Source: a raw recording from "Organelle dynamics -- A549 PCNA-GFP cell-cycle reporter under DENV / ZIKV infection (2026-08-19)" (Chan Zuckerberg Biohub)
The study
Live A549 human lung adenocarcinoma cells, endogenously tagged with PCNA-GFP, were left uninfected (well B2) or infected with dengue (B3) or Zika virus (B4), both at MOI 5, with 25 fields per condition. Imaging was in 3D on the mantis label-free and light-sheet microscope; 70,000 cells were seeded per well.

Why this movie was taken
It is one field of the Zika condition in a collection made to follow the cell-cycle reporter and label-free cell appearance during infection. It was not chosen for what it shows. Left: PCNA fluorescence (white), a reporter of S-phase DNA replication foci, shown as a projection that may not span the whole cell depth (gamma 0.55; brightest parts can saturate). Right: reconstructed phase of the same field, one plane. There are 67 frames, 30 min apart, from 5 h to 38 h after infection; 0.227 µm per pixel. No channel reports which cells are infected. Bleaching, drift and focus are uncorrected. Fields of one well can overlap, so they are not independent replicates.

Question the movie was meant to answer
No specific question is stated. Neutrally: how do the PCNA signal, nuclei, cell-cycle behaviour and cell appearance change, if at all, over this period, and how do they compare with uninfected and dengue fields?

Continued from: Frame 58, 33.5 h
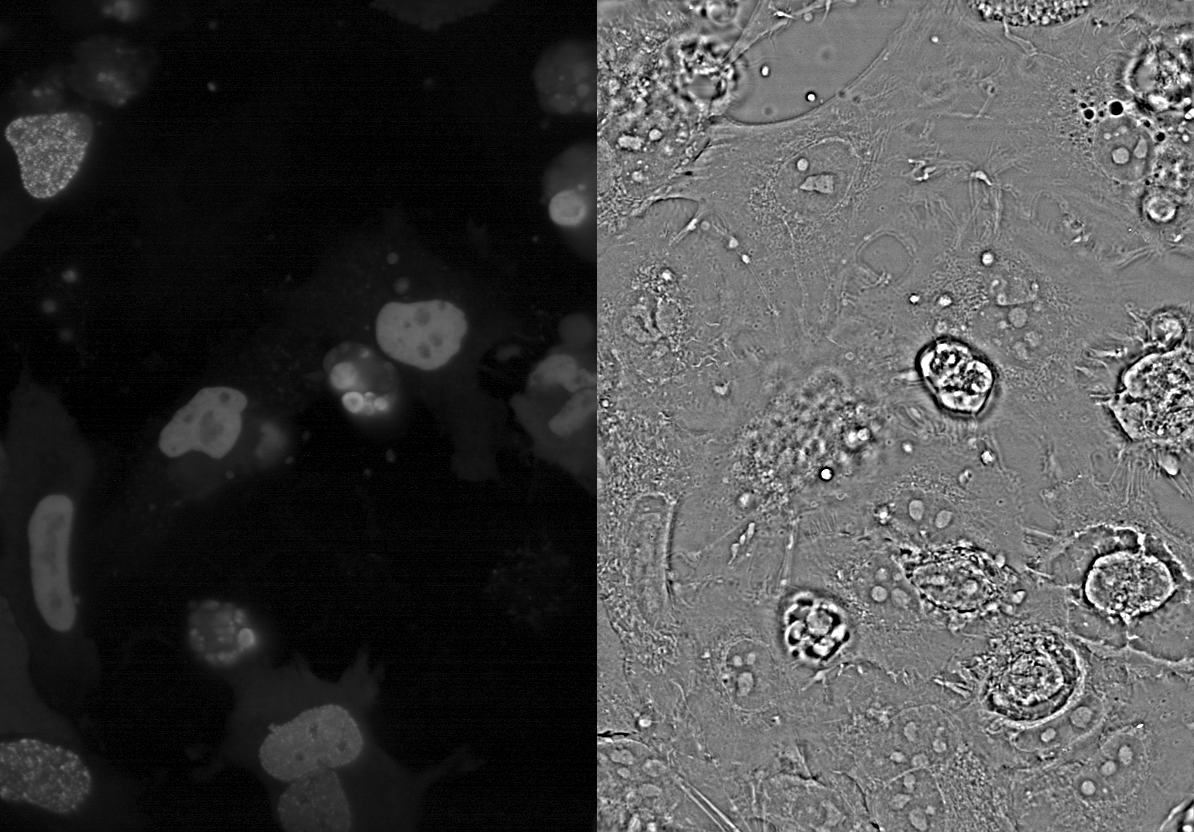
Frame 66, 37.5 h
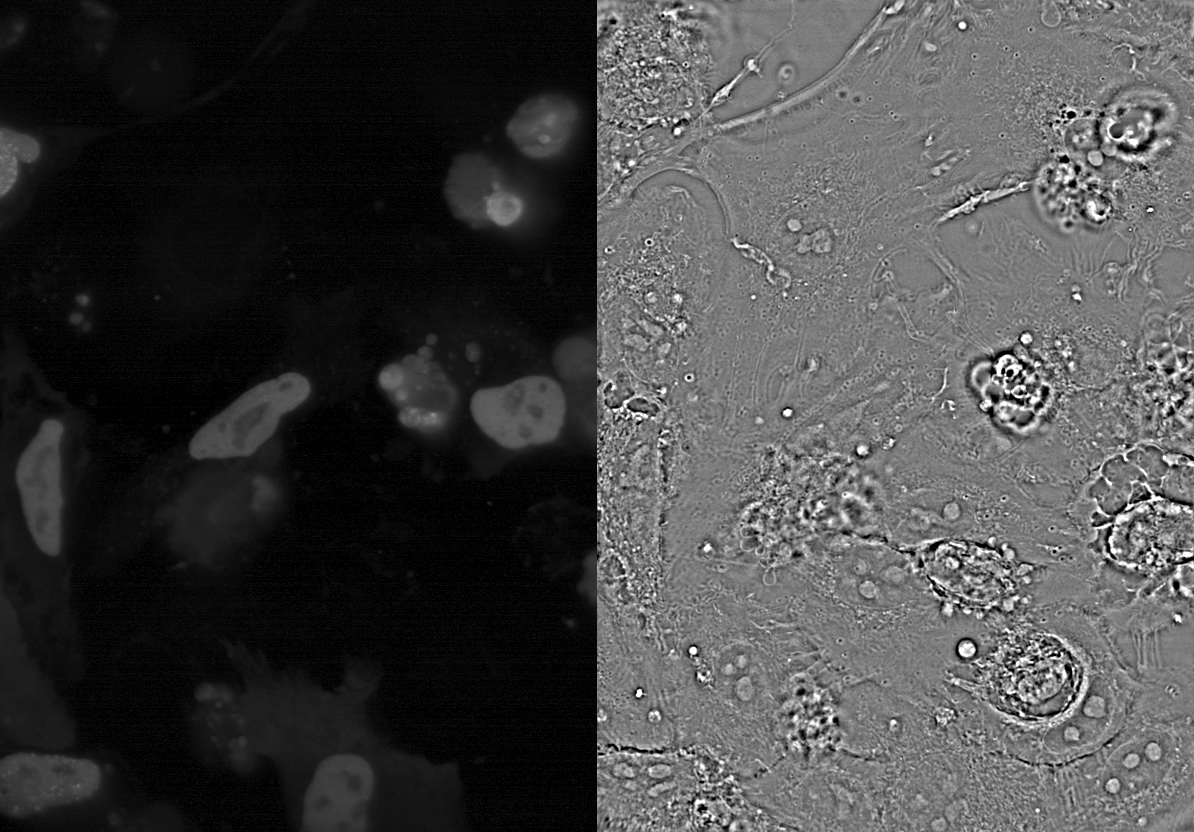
The last replicating nuclei leave S phase while the dying cells break down further. The bottom nucleus, traceable as replicating since 18.5 h, still has fine foci at 35.5 h and is smooth by 36.0 h, an S phase of about 17 h. It shows no coarse late stage. The lower-left nucleus does: its foci gather into brighter clusters from 35.5 to 37.0 h, then collapse to scattered points over a diffuse pool by 37.5 h. It is one of two neighbours that began at 18.5 h and about 20 h, so its S phase also took at least 17 h. Uninfected nuclei in this dataset take about 16–19 h, so slowing by infection need not be invoked. The upper-left nucleus, partly out of view, has weaker foci and a lobed outline.

The right-edge cell progresses from contraction to swelling: its lobed nuclear PCNA, distinct at 34.0 h, gives way to a smoother, dimmer body by 35.0–35.5 h, suggesting nuclear leakage. The lower apoptotic cell loses most of its PCNA after 35.5 h and settles into loose granules, probably secondary necrosis. The central corpse keeps its PCNA bodies longer.

The two central nuclei change shape yet stay intact. No PCNA-positive cell visibly divides, but few remain, and infection is unmarked.

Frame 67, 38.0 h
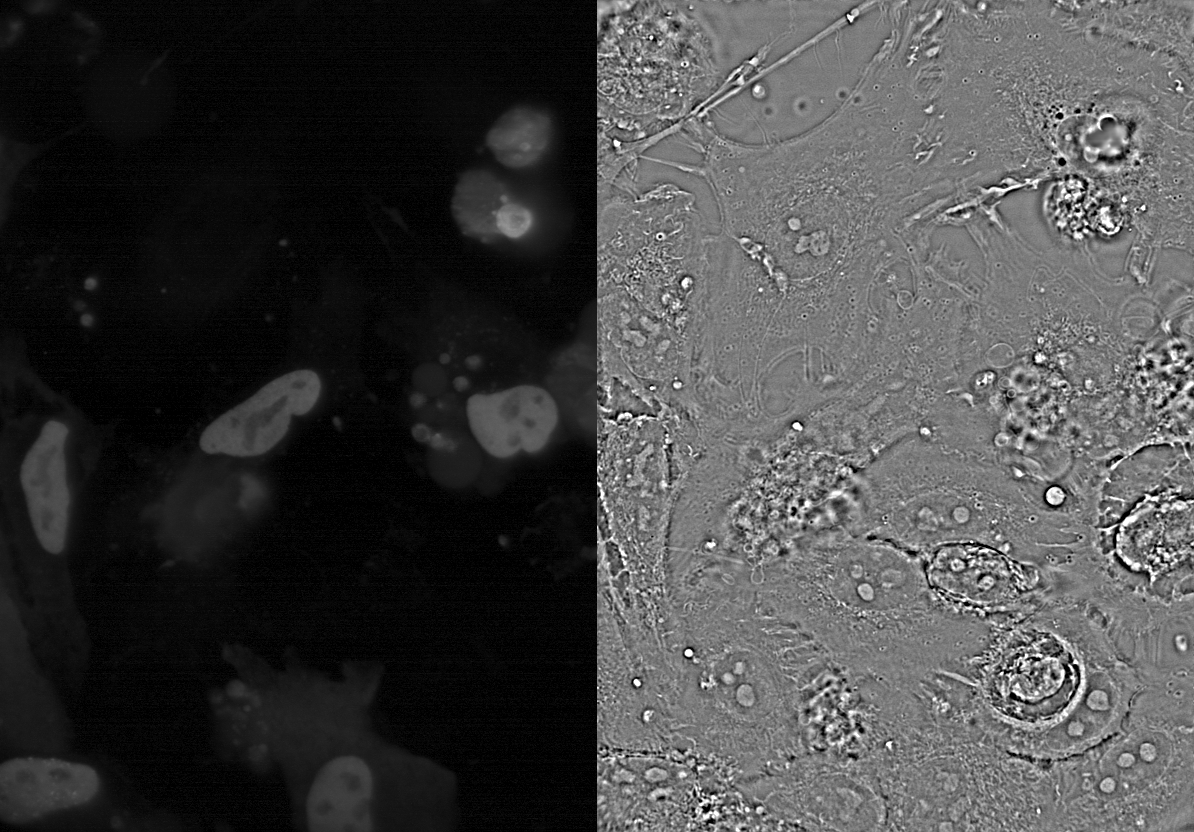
The central corpse now appears to lose its membrane barrier, about 6.5 h after its nucleus fragmented. At 37.5 h it was still a compact, strongly refractive body with PCNA spread through it and brighter bodies at its edge. By 38.0 h it is a loose, low-contrast granular mass, most of its PCNA is gone, and two dim, smooth balloons with a few small PCNA bodies remain. Soluble protein has probably escaped through a failing membrane while condensed fragments hold some back: secondary necrosis, as in the binucleate cell but with a longer delay. The upper-right corpse, by contrast, keeps its compact PCNA remnant.

The right central nucleus gains a small notch underneath, yet both central nuclei keep diffuse PCNA around clear nucleoli, so they remain intact and outside S phase. The lower-left nucleus retains only a few points, supporting the end of replication. Zika may drive these late deaths, but only the uninfected and dengue fields could test that.

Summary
PCNA loads at replication forks and is released when replication ends, so nuclear foci mark S phase. Release into G1 daughters, and later escape from dying nuclei, also show whether the nuclear barrier is intact. From 5 to 16 h, many cells completed this cycle: coarse late foci dispersed within about 30–60 min, G2 usually lasted about 1–3 h, and rounded cells divided and rebuilt PCNA-filled nuclei. Daughters of divisions near 12 h began replicating from 18.5 h.

The balance then shifted toward death; at least nine PCNA-positive cells were lost. One with a malformed nucleus probably died by 18.5 h, and two replicating cells collapsed at 21.5 and 23.5 h. The giant binucleate cell, never seen replicating, contracted at 26–26.5 h, leaked nuclear PCNA by 28.5 h, and burst by 30 h. Further apoptotic-looking collapses followed at 30–34 h, some progressing to probable secondary necrosis. Two of the last replicating nuclei finished at 36 and 37.5 h, while a few PCNA-positive nuclei remained intact.

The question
This movie answers the question partly. It clearly shows the within-field changes: replication and division at 5–16 h, renewed S phase from 18.5 h, then accumulating death, with no PCNA-positive division seen after 15 h, although an untagged cell divided at 26.5–27.5 h. The 5.0, 10.5, 18.5, 28.5 and 38.0 h frames capture this sequence. Cells also moved through the field.

Three uninfected fields show only occasional dead bodies, with PCNA-positive divisions continuing beyond 26 h. One dengue field and a second Zika field also accumulate many corpses by 26.5 h. Death and late loss of division therefore go with infected wells, but there is one well per condition, density differs, infection is unmarked, and other work found wild-type A549 largely protected from Zika-induced death at low dose (PMC7349056). S-phase length, notched nuclei and giant non-replicating cells all occur without infection.

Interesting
1. S phase is long with or without infection. Nuclei here replicated for about 17 h or more, two followed in an uninfected field for about 16–19 h. Slow replication is thus probably a property of these tagged cells or the imaging, not of Zika. Confidence is moderate, from few cells. Lineage tracking of many cells, with EdU pulses and a viral stain, would test it.

2. Nuclear deformation is partly reversible. The binucleate cell's nuclei became kidney-shaped at 20.5–22.5 h; other nuclei notched and then smoothed, while a smooth nucleus fragmented at 31.5 h. A Zika-reorganized ER compartment can make nuclei bean-shaped (PMC8699624), but indented nuclei also appear in uninfected fields, and two giant, non-replicating uninfected cells stayed intact throughout. The cause here is speculative. Imaging ER, tubulin, lamin and viral RNA, with cytoskeletal inhibitors, would separate these.

3. Death appears to have two stages with variable delay. Binucleate contraction preceded rupture by about 4 h; the central cell kept compact PCNA bodies about 6.5 h. Apoptosis followed by secondary necrosis is likely, but primary lytic pathways remain possible. Caspase reporters, membrane-impermeant dyes, and caspase or RIPK inhibitors would distinguish them.

